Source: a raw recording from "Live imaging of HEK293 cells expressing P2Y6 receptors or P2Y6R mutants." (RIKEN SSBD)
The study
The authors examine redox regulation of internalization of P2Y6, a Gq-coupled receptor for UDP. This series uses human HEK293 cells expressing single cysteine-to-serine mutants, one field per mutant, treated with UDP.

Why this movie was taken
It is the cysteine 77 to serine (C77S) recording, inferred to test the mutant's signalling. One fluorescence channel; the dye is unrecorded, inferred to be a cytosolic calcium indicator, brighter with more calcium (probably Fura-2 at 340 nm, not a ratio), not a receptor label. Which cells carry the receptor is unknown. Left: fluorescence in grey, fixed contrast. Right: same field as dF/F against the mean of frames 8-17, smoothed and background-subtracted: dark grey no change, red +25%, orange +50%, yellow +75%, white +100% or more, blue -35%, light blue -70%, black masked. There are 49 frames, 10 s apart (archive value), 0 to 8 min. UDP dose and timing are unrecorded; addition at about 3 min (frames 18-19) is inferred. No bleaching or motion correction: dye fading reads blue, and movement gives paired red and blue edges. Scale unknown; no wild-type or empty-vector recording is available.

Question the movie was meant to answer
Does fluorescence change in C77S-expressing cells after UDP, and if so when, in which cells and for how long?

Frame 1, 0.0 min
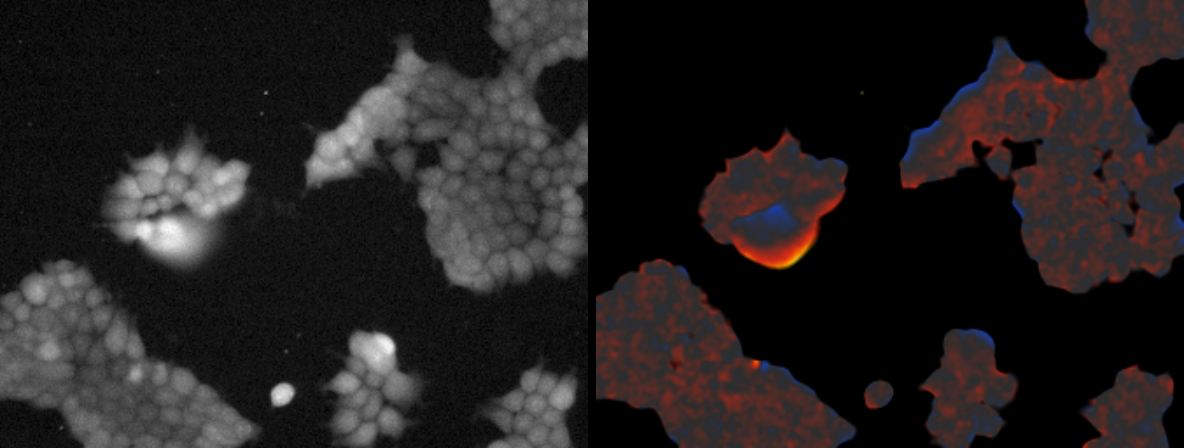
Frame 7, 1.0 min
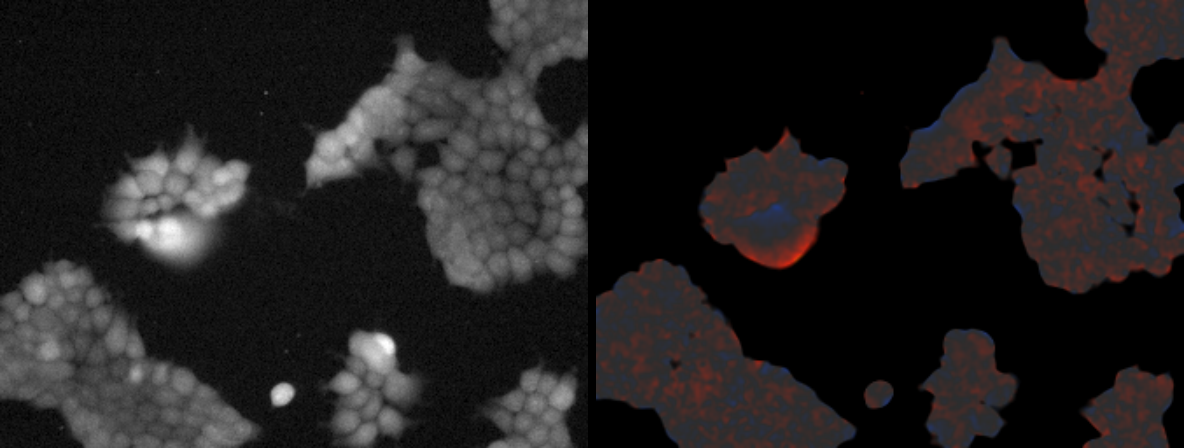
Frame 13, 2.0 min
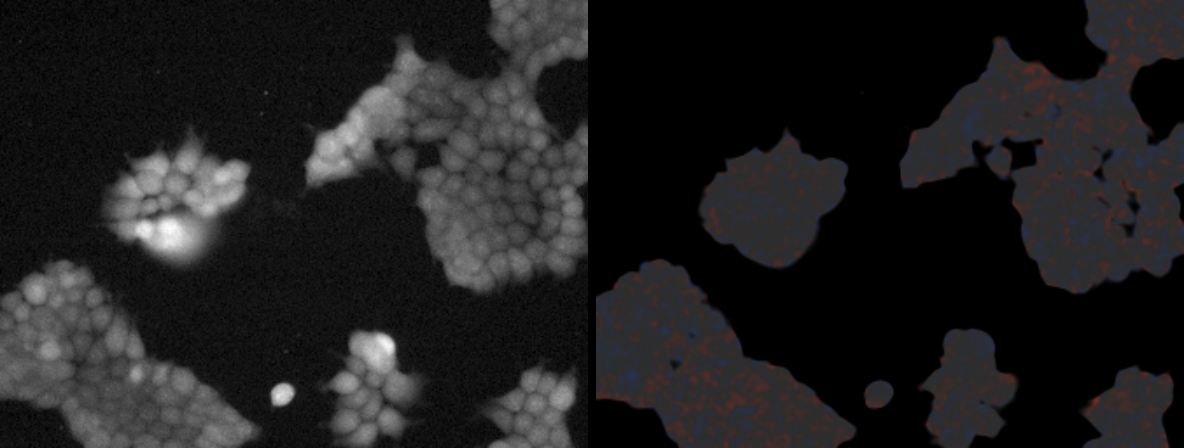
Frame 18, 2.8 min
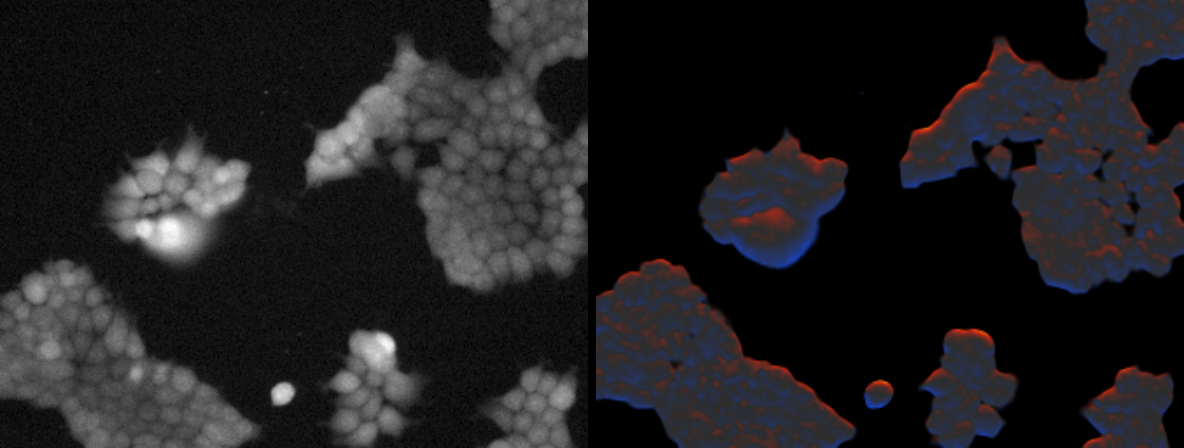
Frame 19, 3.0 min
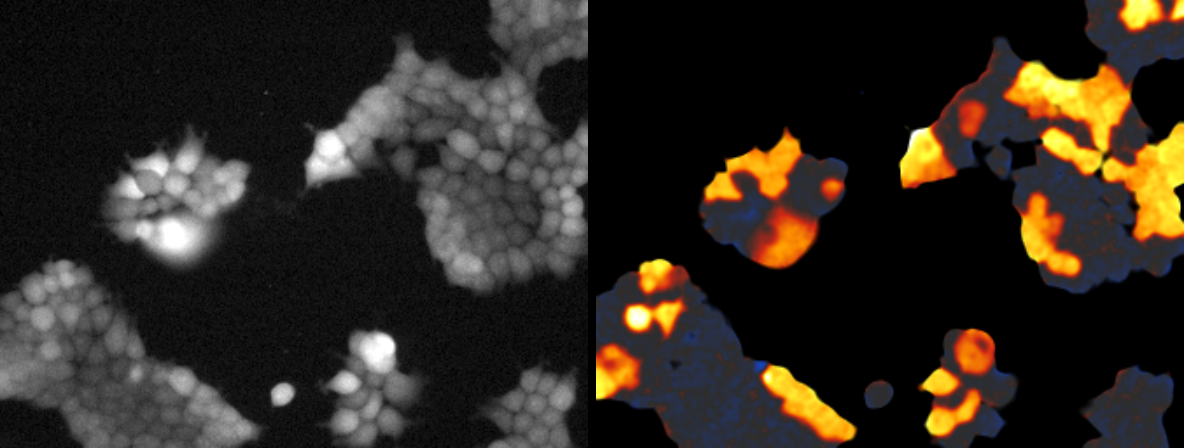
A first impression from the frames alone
The cells active before UDP lie inside the patches that later respond. Seen: the transient at 0.7 min falls inside the left-margin strip that responds at 3.0 min. The weak transient at 1.5 min falls in or at the edge of the responding left-edge patch. A faint cell-sized elevation in mid-arm fades from 0 to about 1.7 min, apparently where the isolated arm responder appears at 3.0 min. The earlier notes treated the two transients as uninformative and missed the arm cell. Only about a third of the cell area responds, so three of three would be about 1 in 27 by chance, but I chose this test after seeing the data. Inference: receptor-bearing cells may already be weakly driven by released nucleotide, by constitutive receptor activity or by the disturbance of mounting the dish. Endogenously excitable cells could also be those that respond to UDP.

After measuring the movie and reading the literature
Cells flickering before UDP later respond to it
In five fields of human cells, one per P2Y6 receptor mutant, all 13 clear calcium flickers seen before the agonist UDP was added were in areas that then responded to UDP (about 5 expected by chance); whether the receptor causes the flickers was not tested.

What cannot be tested comes first: the movies have no receptor tag, vector-only or wild-type field, antagonist or apyrase, so they cannot show that P2Y6 causes anything before UDP. They can show where pre-UDP activity occurs.

The reader's three C77S hints are in the pixels. A left-margin cell flashes at frame 5 (+30%) and a left-edge cell at frames 8-11 (+11%); both lie in areas that rise at frame 19. The arm cell also matches a responder, but it declines slowly, and similar declines in other fields do not follow responders. C77S alone is not significant (2 of 2, p = 0.18).

I took the idea to four sister fields with one detector. They gave 11 transients, 11 in later responders; with C77S, 13 of 13 against 5.4 expected when neighbouring events are moved together (p = 0.00025). Leaving out C159S, which supplies six, gives 7 of 7 (p = 0.0007). Taken singly, only C159S is significant. Weaker detections dilute the result to 14 of 15, 15 of 17 or 16 of 19, and a strict +30% cutoff leaves 9 of 13, still above chance. A cell segmentation gives 9 of 205 responding and 0 of 329 silent cells.

Processing is an unlikely source. Implanted transients are recovered equally in silent areas, no negative events occur, and all 13 peak at the same frame in unregistered, unsmoothed pixels. Limits remain: the export is 8-bit, single-wavelength and inferred to be a calcium dye; the 2.8-min baseline is short; and 8% events are mostly missed.

The likeliest cause, about 60%, is that responders carry the receptor and are weakly driven before UDP. Excitable cells that both flicker and respond are the main rival: 41 of 41 later events also lie in responders, though UDP confounds them. Responses are graded in three fields, so receptor-positive is a threshold. Transients bunch in frames 9-17 and some neighbours fire together, leaving room for released nucleotide or disturbance.

The source paper was not available. The nearest paper opened, PMC11817550, already reports P2Y6-dependent calcium oscillation without agonist in HeLa cells on silicone, absent on glass and with empty vector. What remains is a new case of a known kind: isolated transients in HEK293 fields of five mutants, compared with silent neighbours. It warns that baselines in such assays may not be silent. The deciding test is a long baseline on glass and silicone with tagged receptor, empty vector, apyrase and antagonist, then ATP on UDP-silent cells.

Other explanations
1. Excitable cells both flicker and respond, whatever the receptor: about 25%. For: no vector field; 41 of 41 later events, frames 25-49, also lie in responders, though the ongoing UDP response confounds this; trace noise is higher in responders in C159S and C52S, and brightness in C148S. Against: brightness otherwise similar. Needed: ATP on UDP-silent cells.
2. Handling or released nucleotide activating receptor-bearing cells: about 25%, part of the 60% above. For: late bunching, clustered cells. Against: events at frames 5 and 9-12 precede the inferred addition by over a minute. Needed: apyrase and an untouched baseline.
3. UDP leaking early: under 5%. Could touch only the two C159S events at frames 15-17; both fall by frame 18 before the field rises at 19. Addition time is itself inferred.
4. Detection or motion artefact: under 5% (equal implant recovery; no negative events; raw peaks agree).
5. Chance: C77S alone yes (p = 0.18); pooled p = 0.00025, or 0.002 at the least favourable threshold tested.
6. Arm cell as dye fading or focus rather than calcium: about 50%.

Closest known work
PMC11817550 (opened), Nishimura et al., Cells 2025. Same: P2Y6-transfected cells, Fura-2 and AquaCosmos software, spontaneous calcium events before agonist in about 30% of cells, and agonist-responding cells counted as P2Y6-positive. No oscillation with empty vector or the AAY mutant; persistence under MRS2578 argues against released nucleotide. Differs: HeLa; mouse wild-type receptor; rhythmic oscillation on silicone, absent on glass. Left as new: isolated transients in HEK293 fields of five cysteine mutants, and the within-field comparison with UDP-silent neighbours.
PMC4580325 (not opened; abstract): cell density alters agonist-evoked calcium oscillation in HeLa and HEK293; relevant to the excitability rival.
PMC12341962 (not opened; opening): modelling of HEK293 calcium oscillation, not pre-agonist P2Y6 events.
From general knowledge, not checked: transfected P2Y receptors often raise basal inositol phosphate through released nucleotides.

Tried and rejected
The reader's 1 in 27: rejected; responders cover 43% of C77S cell area and the third event is of another kind. Slow early elevation as a marker of responders: rejected; such blobs lie inside and outside responders across fields, and within C77S early elevation and response are uncorrelated pixelwise, r = -0.007. Per-cell segmentation: kept as a check only; it splits cells and missed one C77S event. Detections of 15-53 voxels at Z>4, mostly one frame, occur in silent areas of C77S, C220S, C148S and C159S: not counted as cell transients, but those of 30 or more that pass the relaxed detector are in the 16 of 19. The two outside sites traced are about 6-7% and within 2 px of a responder. Wording in my first draft that responses are all-or-none and patches sharp: withdrawn, the histograms are graded. A claim that cysteines 52, 77, 148, 159 or 220 are individually dispensable for basal activity: withdrawn as untested. Comparison between mutants: not possible, one field each. Temporal bunching: post hoc.

